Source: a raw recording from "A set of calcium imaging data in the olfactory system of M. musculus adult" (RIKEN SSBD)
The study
Two-photon GCaMP imaging in living adult mice of olfactory sensory neurons and of mitral/tufted cell dendrites in olfactory bulb glomeruli, during controlled nasal airflow and odor presentation. Series vary airflow rate, odor, dilution, and periodic versus continuous airflow.

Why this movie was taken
It is one trial of many, from a tracheotomized mouse expressing GCaMP3 (brighter when calcium rises); mitral/tufted dendrites in glomeruli are inferred. Odor: octylamine 1:100 (inferred from a file label) for 12 s, onset about 55 s (inferred from signal timing in sampled trials, not recorded), so ending near 67 s. Artificial sniffing, one cycle per 0.6 s (inferred). Both panels show the same 378 x 24 µm strip, 0.66 µm per pixel. Top: fluorescence, gray. Bottom: dF/F against the mean of 48-53 s: black no change, red +30%, yellow +80%, white +150% or more, blue -25%, cyan -50%. The fixed scale can clip; a 4 µm blur limits detail; no motion or bleaching correction. 286 frames, 0.098 s apart, each averaging 3 scans, cover 48.0-75.8 s of an 81 s recording.

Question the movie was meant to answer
Does fluorescence in this strip change around the odor period, and if so where, when, and with what relation to the sniff cycle?

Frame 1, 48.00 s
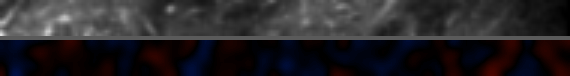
The strip probably crosses several glomeruli of the olfactory bulb, where mitral and tufted cells spread their apical dendritic tufts to receive input from the nose. In mice, sensory neurons expressing the same odorant receptor converge on one or a few glomeruli per bulb and release glutamate there, while periglomerular and short-axon cells shape the dendrites' response. Depolarization opens calcium channels in the tufts, and GCaMP3 brightens as calcium rises, though too slowly to report single spikes. Because the trachea is cut, nasal airflow is set by the artificial sniff, not by the animal's breathing. The experiment will test whether octylamine, an amine, recruits dendrites here, and whether their calcium follows each 0.6 s cycle; airflow alone can also drive some sensory neurons mechanically.

The dendrites are now at their pre-odor baseline. Resting GCaMP3 fluorescence outlines brighter, finely textured neuropil, probably tufts, with oblique processes and darker gaps between them, though this thin strip does not define glomerular borders. The dF/F map shows only a weak patchwork of small rises and falls, with no whole territory active. Since this frame belongs to the reference period, the patches probably mix noise, slight tissue motion and perhaps spontaneous or sniff-driven activity, which one frame cannot separate.

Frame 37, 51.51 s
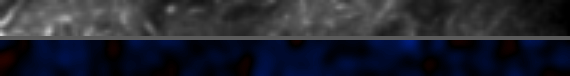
The dendrites remain at their pre-odor baseline, but the central tufts are already following the artificial sniff. Their GCaMP3 rises and falls by about 10% of baseline every 0.60 s, at a steady phase, and the dim neuropil beyond the dark gap follows in step at about 5%. The brighter neuropil at the opposite end scarcely moves, at about 1%, so this is not a shared brightness artefact, and the tissue does not shift enough to produce it. Inhaled air is therefore probably driving some sensory neurons, mechanically or through background odor. In other work, anesthetized mice showed such baseline sniff locking in most sensory-neuron glomeruli and in about two thirds of tufted cells, but in under a fifth of mitral cells (PMC7378796), so tufted dendrites may contribute much of it here.

At 51.51 s fluorescence sits a few percent below reference across bright neuropil and dark gaps alike. In the central tufts this falls near the low point of a sniff cycle. The equal dip at the far end, which hardly follows the sniff, needs a shared cause such as slow drift, bleaching or diffuse neuropil signal. Any octylamine response will have to exceed the sniff rhythm as well as this drift.

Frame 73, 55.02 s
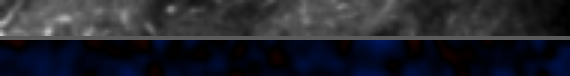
The tufts have not begun an octylamine response, although the inferred odor onset has just arrived. The central dendrites keep rising and falling with each 0.60 s sniff by about 8-9%, but the level they ride on sinks. Averaged over whole cycles, their GCaMP3 lies about 4-7% below reference from roughly 52 to 54.4 s, then returns to about -1% by 54.7 s. The dim neuropil still follows the sniff at about 4-5% and dips more weakly, while the bright end lies about 2% low and stays almost unmodulated.

Because the dip survives averaging over the cycle, it is not merely a sniff trough sampled repeatedly. It is deeper in the central territory than elsewhere, which would fit a slow waning of spontaneous or airflow-driven input there, or more local inhibition, on top of slight drift or bleaching across the strip. The return toward baseline is not evidence of odor drive: octylamine must still reach the epithelium, activate receptors and recruit glutamate release, which should lift calcium above the ordinary sniff peaks.

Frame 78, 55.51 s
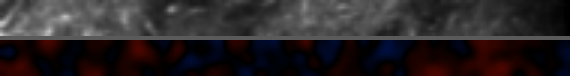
The tufts are still passing through an ordinary pre-odor sniff cycle, and no octylamine response can be separated from it. The dim neuropil rises to only about +4% between 55.2 and 55.5 s, just when its next sniff peak is due, and it had reached about +5% in an earlier cycle. The central tufts climb over the same moments from about -5% to reference, which is their usual upswing. The brighter neuropil at the opposite end reaches about +2%, within its baseline wandering.

The small lag and unequal strength between these regions therefore probably reflect how strongly airflow drives each one, together with noise that low resting fluorescence exaggerates in the dim territory. Odor-driven glutamate release should instead depolarize the tufts enough to lift calcium well above the preceding sniff peaks. That has not happened by 55.51 s. Because the odor time was inferred from such signals, it gives no independent latency.

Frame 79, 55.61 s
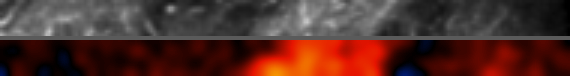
The central tufts have abruptly begun a strong calcium response, probably octylamine input arriving on one inhalation. Within about 0.1 s, GCaMP3 there goes from near baseline to about +40% in the core, four times its usual whole sniff swing. The rise begins just when the pre-odor rhythm would start its next upswing, so the inhalation that ordinarily brings air now probably brings odor too. The active territory spans about 90 µm and ends sharply at the dark gap on its dimmer side. That size and edge fit a section through one mouse glomerulus, although the strip cannot show its full outline. Its fine processes brighten largely in place, so tissue motion is an unlikely cause.

So steep a rise implies that many dendrites depolarized together. Synchronous sensory-neuron glutamate release could do this, and in other studies glutamate spillover and gap junctions amplify and synchronize tufts within a glomerulus. The dim territory is also starting up, at about +11%, already above its pre-odor sniff peaks, while the brighter neuropil at the far end is only at about +4%.

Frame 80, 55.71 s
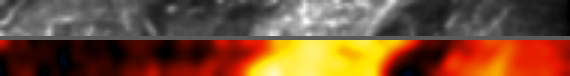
The central tufts are still loading with calcium, and a second group of dendrites beyond the dark gap is climbing with them on the same inhalation. In about 0.1 s the central territory goes from roughly +30-50% to +80-105%. The dim neuropil goes from about +11% to about +40%, and its processes also brighten in raw fluorescence. The gap between them stays at or below about +15%, so light spreading from the center cannot easily explain the second response.

These are probably two glomeruli driven almost together, the dim one more weakly in relative terms. Since it had already left baseline at 55.61 s, any delay is shorter than about 0.1 s, close to the time resolution. Its sensory neurons may carry receptors less sensitive to octylamine, or its tufts may receive more feedforward inhibition. The brighter neuropil at the far end remains near +4%, showing that recruitment is selective. GCaMP3 lags calcium, so the climb may outlast the depolarization that set it off. Less than one cycle has passed since onset, so whether odor-driven calcium repeats with each sniff is still open.

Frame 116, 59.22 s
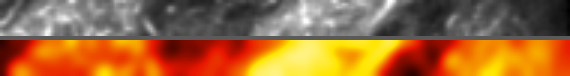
Two glomeruli are now pulsing with every sniff, while a third territory is being recruited slowly. The central tufts reach about +145% at 55.90 s and clip the scale at the next two peaks. Their calcium then falls and rises by at least 30% each 0.60 s, and the dim territory swings by a similar amount in phase, between about +60% and +90%. Each inhalation probably delivers a fresh burst of sensory-neuron glutamate, with calcium only partly cleared before the next one. The central tufts also sag: averaged over the cycle they go from about +140% to about +120%. The +100% at 59.22 s is a trough.

The dim territory keeps its average. The brighter neuropil at the far end is only at about +8% at 56.29 s, then ramps to about +45% with barely a ripple, its fine processes brightening in place. In other work, successive inhalations produced adapting glutamate input in strongly responsive glomeruli and slowly increasing input in weakly responsive ones (PMC8059884), which would fit these opposite trends. Odor building up in the mucus could also cause the ramp, and receptor adaptation, synaptic depression or presynaptic inhibition the sag. The tissue between the far end and the center rises to about +35% within 0.4 s in step with the center, so it may hold dendrites of that glomerulus or out-of-focus light from it.

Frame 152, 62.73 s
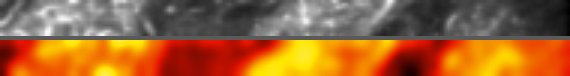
The central and dim glomeruli keep following each sniff while the late territory reaches its maximum. Central calcium still swings by nearly 40% every 0.60 s and the dim territory by nearly 30%, peaking together. The central cycle average slides from about +120% to about +98%, and its core and the side toward the dark gap decline together. The dim average dips to about +67% near 61.3 s and recovers to the mid 70s. Although the three territories look alike at 62.73 s, that is a trough for the first two. The central tufts had been at +113% about 0.3 s earlier, so their activity has not converged with the others.

The late tufts climb to about +62% by 61 s, hold for roughly a second, then ease to about +57%. They carry only a small sniff ripple, about 6%, which peaks roughly 0.15 s after the other two. Weak, slowly summed input could give this shallow, delayed ripple; glomeruli differ in how tightly their glutamate input follows inhalation (PMC8059884). The central decline while the large swings persist fits partial adaptation of receptors or synapses better than loss of odor. Inhibition by short-axon cells remains possible, but matching time courses would not prove it.

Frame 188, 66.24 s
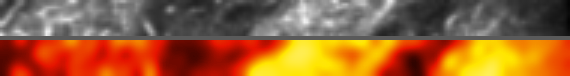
The late-recruited tufts are losing calcium while every inhalation still drives the other two glomeruli strongly. The late territory holds about +55% until roughly 64.2 s, then declines steadily to about +30-35% by 66.24 s, its fine processes dimming in place. Over the same cycles the central tufts keep swinging by nearly 40% and the dim ones by about 27%, in phase. The central average drifts from about +99% to +90%, and the dim average stays near +78-83%, so neither shows an abrupt change.

Full-size pulses in the neighbours show that the sniff is still bringing effective stimulus, so loss of odor is an unlikely cause of the late territory's decline, which begins about 3 s before the inferred odor end. Weak input to this glomerulus may be adapting in its receptors or synapses. Alternatively, short-axon and periglomerular cells driven by the stronger glomeruli may be suppressing it, though nothing here reports inhibition. Uniform bleaching cannot explain a fall confined mainly to one territory, and the image shows too little lateral movement to produce it.

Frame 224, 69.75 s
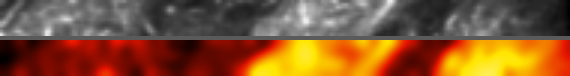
The tufts are losing their sniff-driven calcium pulses, probably because inhaled air no longer carries octylamine. The last full-size pulse peaks at 67.22 s, at about +106% in the center and +96% in the dim territory. The next, at 67.80 s, is already smaller. Within one cycle the central average drops from about +90% to +77%, and the late territory steps from about +26% to +20%. The reduced pulse begins about 12 s after the response began, matching the 12 s exposure and an odor end near 67 s.

The two strong glomeruli then part ways. In the dim territory the swing fades from about 27% to a few percent by 69.75 s, mainly because the peaks disappear, leaving a steady level near +70%. The central tufts still swing by roughly 25-30% around an average that settles near +68%. Calcium this high more than 2 s after the pulses shrink suggests a slow, tonic drive rather than GCaMP3 decay alone. Octylamine held in the mucus or sustained circuit activity could supply it, and elsewhere some glomeruli show glutamate input that returns slowly to baseline after odor offset (PMC8059884). The late territory, already declining, ends near +15%.

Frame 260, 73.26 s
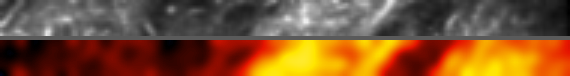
The central and dim glomeruli keep their tufts loaded with calcium about 6 s after the inferred odor end, but they are doing so with little help from each sniff. The dim territory sits near +70% with no clear 0.60 s rhythm, no larger than its pre-odor swing of about 5%. The central tufts average about +67-75%, with a brief lift near 71 s, and their sniff swing shrinks from about 23% to about 13%, approaching its pre-odor size of about 9%. The late tufts drift from about +15% to +10%.

High calcium without strong pulses points to a source slower than the inhalation. Octylamine is a base that is largely protonated at neutral pH, so some may be retained in the mucus and keep receptors active. Alternatively, recurrent excitation among external tufted and mitral cells may sustain the tufts, with ordinary airflow adding the remaining central ripple. The movie reports neither odor concentration nor glutamate, so it cannot choose. The last glomerulus recruited is the first to recover, as expected if its sensory neurons need more octylamine, although its decline began before the odor ended.

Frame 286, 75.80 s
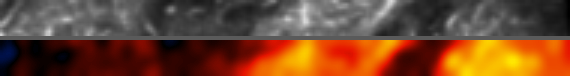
The central and dim glomeruli are still holding calcium in their tufts as the movie ends, nearly 9 s after the inferred odor end, but both are now slipping. The central average falls from about +72% to +63% and the dim one from about +67% to +62%. The late-recruited territory has essentially returned to rest, at about +6%, with a small patch at its outer edge slightly below reference, perhaps mild inhibition, bleaching or focus drift.

The central tufts still follow the sniff weakly, swinging by about 11% every 0.60 s, close to the 9% they showed before odor. Their low value at 75.80 s, about +55%, falls where a trough was due, so it is not an abrupt offset. The dim territory shows no clear rhythm. Airflow thus probably drives the center about as it did at baseline, but on top of calcium that is still raised.

Octylamine probably recruited three glomeruli with different onsets, sniff coupling and recoveries. Lingering odor or recurrent excitation could sustain the two still active.

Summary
In the olfactory bulb, sensory neurons expressing the same receptor converge on glomeruli and release glutamate onto mitral and tufted dendrites, whose depolarization admits the calcium that GCaMP3 reports. From 48.00 to about 55.5 s, the presumed central tufts already rose and fell by about 9% with each 0.60 s sniff, the dim territory by about 5%, and the brighter far end hardly at all. At 55.61 s, on the next upswing due, the central territory, about 90 µm wide, jumped to about +40%. The dim territory beyond a dark gap began in the same 0.1 s and reached about +40% by 55.71 s. Both then pulsed once per sniff, in phase, for about 20 cycles, by 30-40% in the center and nearly 30% in the dim territory. The central cycle average sagged from about +140% to +90%, while the dim average stayed near +67-83%. The far territory ramped over several seconds to about +62% near 61-62 s, with only a 6% ripple, and declined from about 64.2 s. After 67.22 s the pulses shrank, yet both strong territories still averaged about +62% at the end, while the late one was near +6%. Octylamine probably recruited three glomeruli whose drive, adaptation and inhibition differed, though the strip cannot confirm their borders.

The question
The movie answers most of it. Fluorescence rises strongly in three territories, and less in the gaps beside the central one (48.00 and 55.51 s against 59.22 and 66.24 s). Two start at 55.61 s, and the third climbs mainly after about 56.3 s. This is not an independent odor latency, because the odor time was inferred from such signals. Pulses shrink from the cycle peaking at 67.80 s, about 12 s after the response began, which agrees with the stated 12 s exposure. The sniff relation is clear: the central and dim territories follow the 0.60 s cycle strongly and together during odor, the late one weakly and about 0.15 s behind. After odor, locking fades in the dim territory and shrinks toward its pre-odor size in the center. Sniff phase relative to inhalation is unknown, since airflow was not recorded. The pre-odor rhythm shows that airflow alone drives some calcium, but one trial without a matched clean-air trial cannot prove that the larger response is specific to octylamine.

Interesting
1. The response separates into a pulsed part and a tonic part. Pulses shrink after 67.22 s and vanish in the dim territory, while calcium there stays near +70% until about 73 s and +62% at the end. I am confident of the separation. Lingering octylamine or recurrent tufted-cell excitation could sustain the tonic part, and that is a guess. A photoionization detector, longer recordings and glutamate imaging would show whether input continues.

2. The late territory ramps with little sniff coupling and begins to decline near 64.2 s, about 3 s before the odor ends, while its neighbours still pulse at full size. Weak, adapting input or lateral inhibition from short-axon cells could explain it. The early decline is well supported, its cause is not. A dilution series and silencing of short-axon cells would test this.

3. The central cycle average sags by about a third while its pulses stay large and the dim average holds. Adaptation may be specific to each glomerulus, as other work found adapting and facilitating glutamate input side by side (PMC8059884). Imaging sensory-neuron terminals alongside the tufts, with GABA-B receptors blocked, would separate receptor adaptation from presynaptic inhibition.

